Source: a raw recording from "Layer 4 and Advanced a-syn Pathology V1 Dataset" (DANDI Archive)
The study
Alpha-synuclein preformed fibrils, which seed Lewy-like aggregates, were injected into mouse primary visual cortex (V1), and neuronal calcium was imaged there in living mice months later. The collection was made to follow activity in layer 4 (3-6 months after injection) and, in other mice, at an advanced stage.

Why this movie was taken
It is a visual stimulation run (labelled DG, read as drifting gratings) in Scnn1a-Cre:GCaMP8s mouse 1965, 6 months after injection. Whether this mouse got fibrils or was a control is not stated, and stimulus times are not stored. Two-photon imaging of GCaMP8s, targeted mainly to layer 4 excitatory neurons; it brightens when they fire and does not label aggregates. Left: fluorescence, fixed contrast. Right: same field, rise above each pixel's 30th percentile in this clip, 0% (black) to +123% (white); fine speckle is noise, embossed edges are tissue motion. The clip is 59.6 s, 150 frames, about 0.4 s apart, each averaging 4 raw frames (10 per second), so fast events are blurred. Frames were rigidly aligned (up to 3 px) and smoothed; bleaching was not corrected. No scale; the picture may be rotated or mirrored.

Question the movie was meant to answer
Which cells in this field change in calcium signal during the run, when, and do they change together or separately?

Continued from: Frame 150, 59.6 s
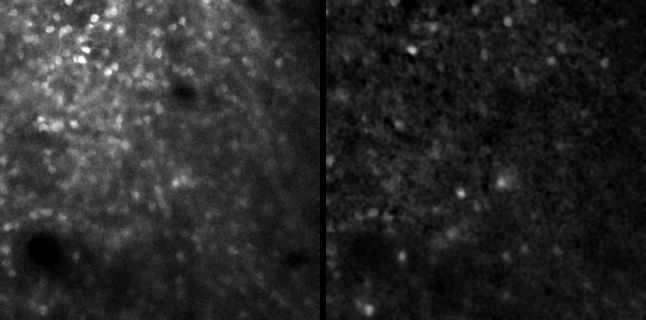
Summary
Mostly layer 4 excitatory neurons of V1 fire on thalamic and local cortical input. Spikes admit calcium, which brightens GCaMP8s until it is cleared. Here activity stayed sparse, and its members kept changing. About six scattered somata were elevated at 0 s, and two dense-region neighbours rose almost together from 2.0-2.4 s. The broadest recruitment began at 6-7 s, with about twenty of a hundred candidate somata clearly up. Many stayed high, with shared dips, until about 20-22 s, probably through repeated spiking. Smaller sets followed: a large-vessel cell near 24.8 s, the short row's end cell at 27.2 s, a cell on the slanted process at 23.6 and again at 31.2 s, a dense-region cell at 40.0 and again at 52.4 s, and the cell above the central vessel at 43 s. After near silence at 49.2-49.6 s, a staggered recovery ran to 59.6 s. Over this lay a field-wide diffuse signal that rose and fell with a period of about 4.0 s. Cells stayed sharp through most of its collapses, so it is probably synchronous neuropil calcium rather than focus. In layer 2/3 of mouse V1, neuropil follows gratings more reliably than somata do and fluctuates coherently over at least 200 µm (PMC5519560).

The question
Partly answered. The cells that change are a scattered minority, mainly in the dense region, around the short row and near the vessels, and at mid-field. They change mostly separately: at 9.6 s many somata are high while the diffuse signal is nearly absent, and at 24.8 s a different few remain. Some rise close together, as near 2.4 s and 6-7 s, then end apart. Shared with them is the 4 s rhythm, in which tissue and nearly all somata dim by about a fifth at once, near 5.2, 9.6, 13.4, 17.8 and 25.4 s for example. Its regularity makes a repeating stimulus cycle a good guess. Movement briefly smears cells near 21, 28-30 and 45 s, and changes there are poor evidence. Averaging to 0.4 s hides firing order. Without stimulus times or treatment, the movie cannot show tuning or any effect of alpha-synuclein.

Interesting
1. The field keeps a 4.0 s rhythm, with steady phase for the whole minute. The same period appears in two other runs from this mouse and one from another mouse, but not in single runs from two further mice. Visually driven neuropil is likeliest, and regional differences in its spread support this; a brightness change common to the whole image is not excluded. Rhythm: fairly sure; cause: unsure. Recorded stimulus times, a blank-screen run and a calcium-insensitive red label would test it.

2. Some somata stay elevated for many seconds; the cell at the left of the dense region is up, with dips, from about 6 to 21 s, across nearly four cycles of the rhythm. In mouse V1, GCaMP8s falls by half in about 0.14 s after a visual stimulus (PMC10060165), so sustained firing is likely, though slow calcium clearance is possible. Duration: fairly sure; cause: unsure. Targeted electrical recording during imaging, compared between fibril and control mice, would test it.

3. A mid-field soma brightens with a local glow beside it at 53.2 s and again at 59.6 s. This could be its own dendrites or nearby co-active neuropil; out-of-focus light is equally possible. Low confidence. Sparse labelling with fast multi-plane imaging would trace the source.

